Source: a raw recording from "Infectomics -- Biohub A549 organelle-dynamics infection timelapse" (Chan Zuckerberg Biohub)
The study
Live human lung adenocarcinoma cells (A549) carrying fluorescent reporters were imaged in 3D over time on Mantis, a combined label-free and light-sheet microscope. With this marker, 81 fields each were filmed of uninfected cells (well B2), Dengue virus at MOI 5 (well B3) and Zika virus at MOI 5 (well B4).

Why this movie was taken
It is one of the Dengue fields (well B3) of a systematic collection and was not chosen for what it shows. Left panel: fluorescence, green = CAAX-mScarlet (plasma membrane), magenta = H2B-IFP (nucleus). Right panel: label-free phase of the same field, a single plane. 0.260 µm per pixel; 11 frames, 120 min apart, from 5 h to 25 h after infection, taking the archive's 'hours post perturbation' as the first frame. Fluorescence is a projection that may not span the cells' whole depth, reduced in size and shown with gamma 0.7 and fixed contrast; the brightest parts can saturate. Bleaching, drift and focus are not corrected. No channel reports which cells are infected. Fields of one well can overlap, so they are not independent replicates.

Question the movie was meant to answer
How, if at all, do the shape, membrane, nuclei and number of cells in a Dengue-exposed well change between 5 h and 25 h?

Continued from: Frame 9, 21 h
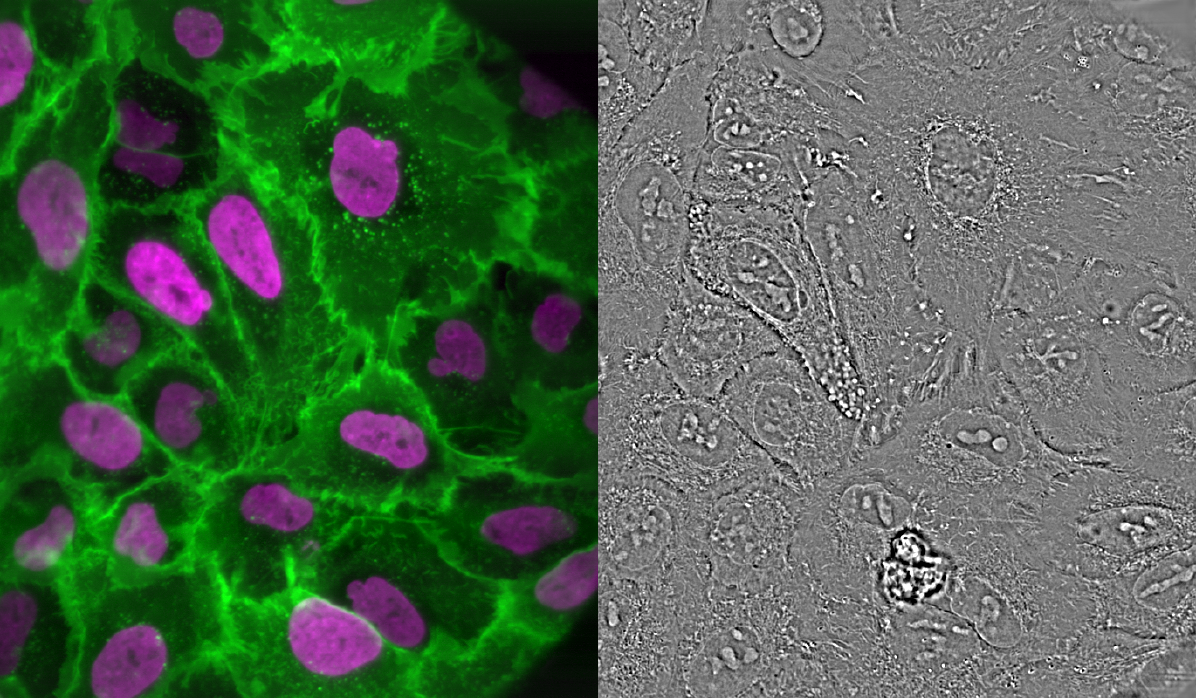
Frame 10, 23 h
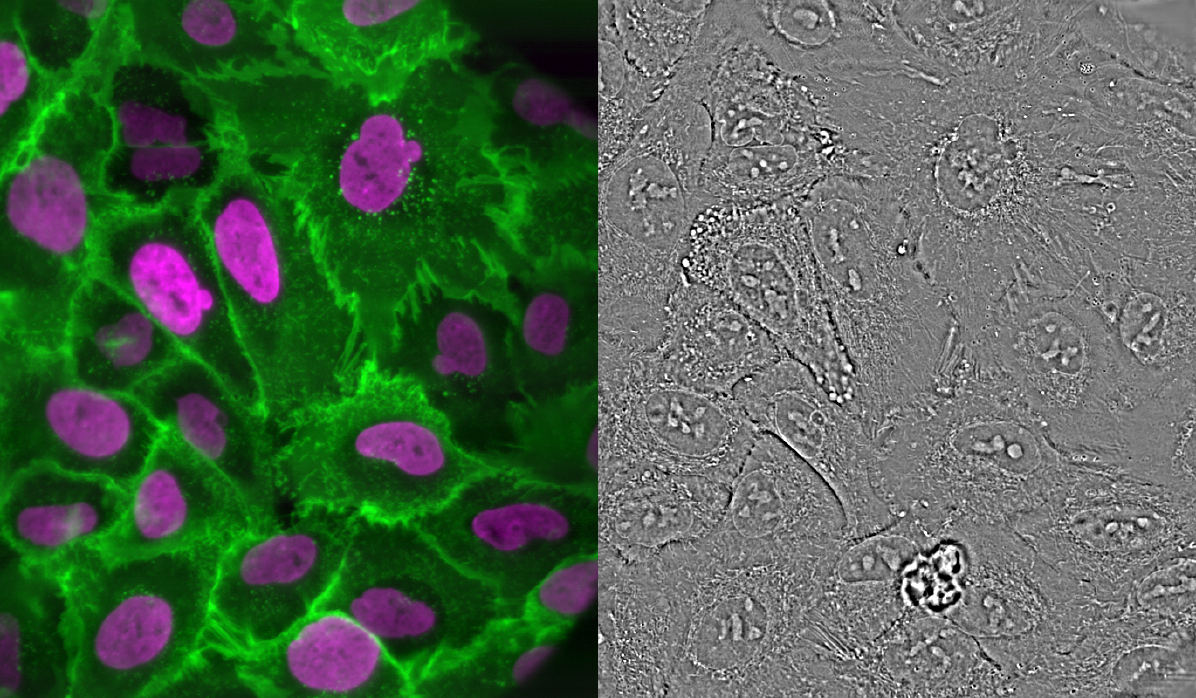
The sheet is settling after its run of divisions, and the recent daughters are maturing. The lower-left pair now have smoother nuclei with clear nucleoli, as expected when envelopes expand after mitosis. A CAAX-mScarlet band crosses one of them, perhaps a membrane fold or a neighbour's edge lying over it. The crescent nucleus has become a longer oval but keeps its small bud, so that deep hollow was also reversible.

The granular, wedge-shaped cell neither divides nor dies. The cluster of bright granules at its upper margin, small at 21 h, has grown into a broad band while the tail is less packed, so the organelles redistribute within a living cell. The nucleus keeps its nucleoli, though its bud is more distinct, which leaves stress possible but weakens late death.

To its lower right, a cell has drawn in one side, leaving a fringe of short protrusions and a small gap, consistent with local edge retraction. The upper lobed nucleus keeps the broad lobe and side bud it has carried for hours, so in this cell the deformation is stable. No new mitosis or clear death is evident, and nothing here is specific to Dengue.

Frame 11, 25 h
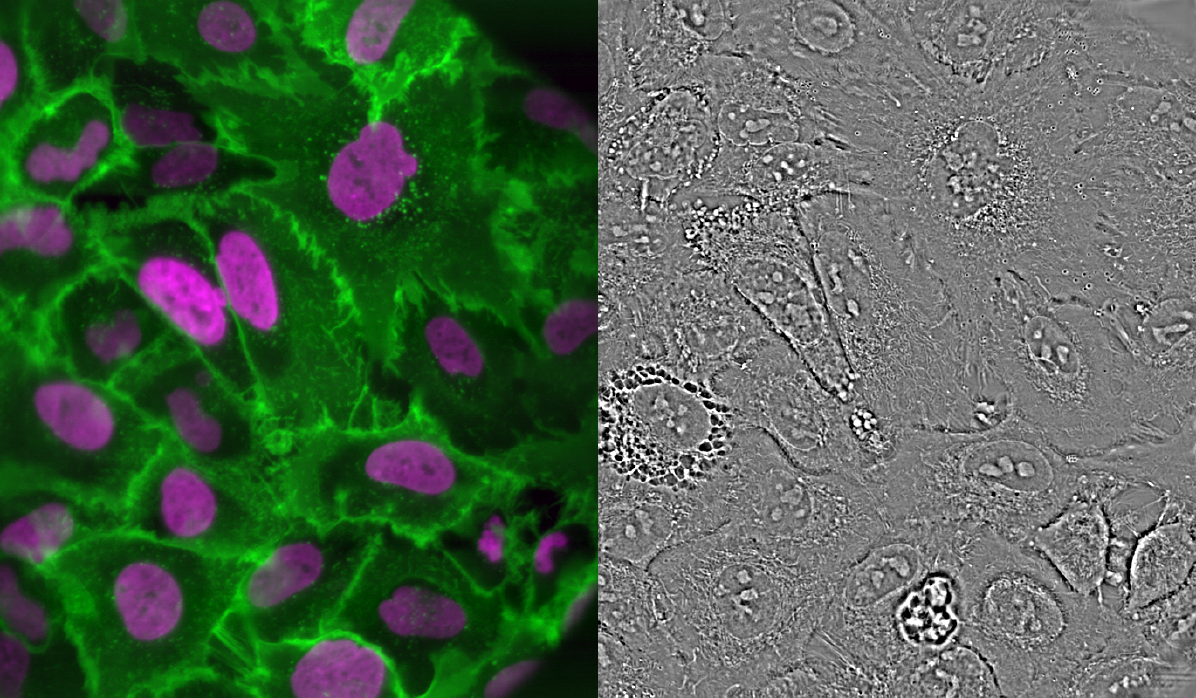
Division continues at 25 h, while one cell shows the clearest possible stress response so far. At the lower right, the cell with the elongated nucleus has apparently divided: two angular bodies with compact, irregular chromatin face each other across a gap crossed by strands, consistent with late division. At the upper left, one large nucleus has been replaced by two irregular ones, the upper in a drawn-in cell. Each holds a little over 40% of the H2B-IFP signal of the nucleus at 23 h, so these are most probably its daughters.

At the left edge, a cell that looked ordinary at 23 h now packs vacuole-like bodies, about 1-3 µm across, around an intact, nucleolated nucleus. They are phase-dark, unlike its bright nucleoli and the wedge cell's bright granules, which favours watery vacuoles over lipid droplets. Zika is known to vacuolate some cells by swelling the ER (PMC7508361), but swollen endosomes or lysosomes, or ER stress without virus, remain possible.

The wedge cell's tail has lost many granules; a granular, CAAX-mScarlet-ringed packet beyond its tip was probably shed. The dim daughter's bud now lies apart from its nucleus, suggesting a micronucleus. No clear new death is evident.

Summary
These A549 cells form a motile epithelial sheet that changes neighbours without coming apart. From 5 to 13 h, contacts are made and lost within two hours, and nuclei indent, lobe and smooth again, probably as crowding and cytoskeletal forces deform them. CAAX-mScarlet ruffles and protrusions turn over at cell edges, and endosome-like puncta around the upper lobed nucleus lie closer to its rim from 13 h. From 15 h, division takes over. A budded cell has two rounded daughters at 15 h. A weakly labelled cell goes from probable metaphase at 17 h to two interphase nuclei at 19 h. Two further divisions finish by 21 h, another was probable at 17-19 h, and two more appear at 25 h. Daughters respread and rebuild nucleoli within about two hours. One cell at the left edge probably dies by apoptosis at 17 h, though its end is not seen. Possible stress appears late: one cell tapers from 17 h and crowds bright granules into its tail by 21 h, and another fills with vacuole-like bodies at 25 h.

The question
The movie answers partly. It describes the changes but cannot attribute them to Dengue. The sheet stays spread and joined throughout. Nuclei deform mostly reversibly (5, 11, 15 h), though lobes and buds persist in some cells and lobing was already present at 5 h. Nuclei in view number roughly 24 at 5 h, under 20 at 11 h and near 30 at 25 h. Divisions (15-21, 25 h) contributed, but cells crossing the field edges prevent a true growth rate; three uninfected fields also gain nuclei (about 13-19 to 20-27). One probable death (17 h) and two possibly stressed cells are too few to show virus damage here. Comparison suggests a late difference: phase-bright granules roughly double in this field from 17 h and rise in two other Dengue-well fields by 21-23 h, where rounded or fragmenting bodies and gaps also appear, while granules show no trend in the uninfected fields. These are single wells with no infection marker, so the link is suggestive only.

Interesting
1. The left-edge cell acquires vacuole-like bodies, about 1-3 µm across, between 23 and 25 h, around an intact nucleus. They are phase-dark while nucleoli are bright, which argues against lipid droplets, though defocus can alter contrast in a single plane. CAAX-mScarlet does not clearly outline them, which weakly favours swollen ER over plasma-membrane-derived endosomes. None like them was seen in three uninfected fields; any viral link is uncertain. Staining for LAMP1, an ER marker and Dengue NS3 or dsRNA would test this.

2. The budded cell that divided by 15 h gave a daughter that also has a bud, apparently separate at 25 h. This could be recurrent chromosome missegregation or an inherited micronucleus, common in cancer lines. The lineage is moderately certain. Faster 3D imaging with lamin and centromere markers would help.

3. The cell with the brightest H2B-IFP was compact at 5 h, spread by 11-13 h, tapered from 17 h, then became a granular wedge that probably shed a packet by 25 h, without dividing. Its phase-bright granules look denser than the other cell's vacuoles, so the two responses may differ. Shedding might expel damaged organelles or reflect tail breakage. Confidence is low; imaging every few minutes with lysosome, lipid and viral markers could decide.

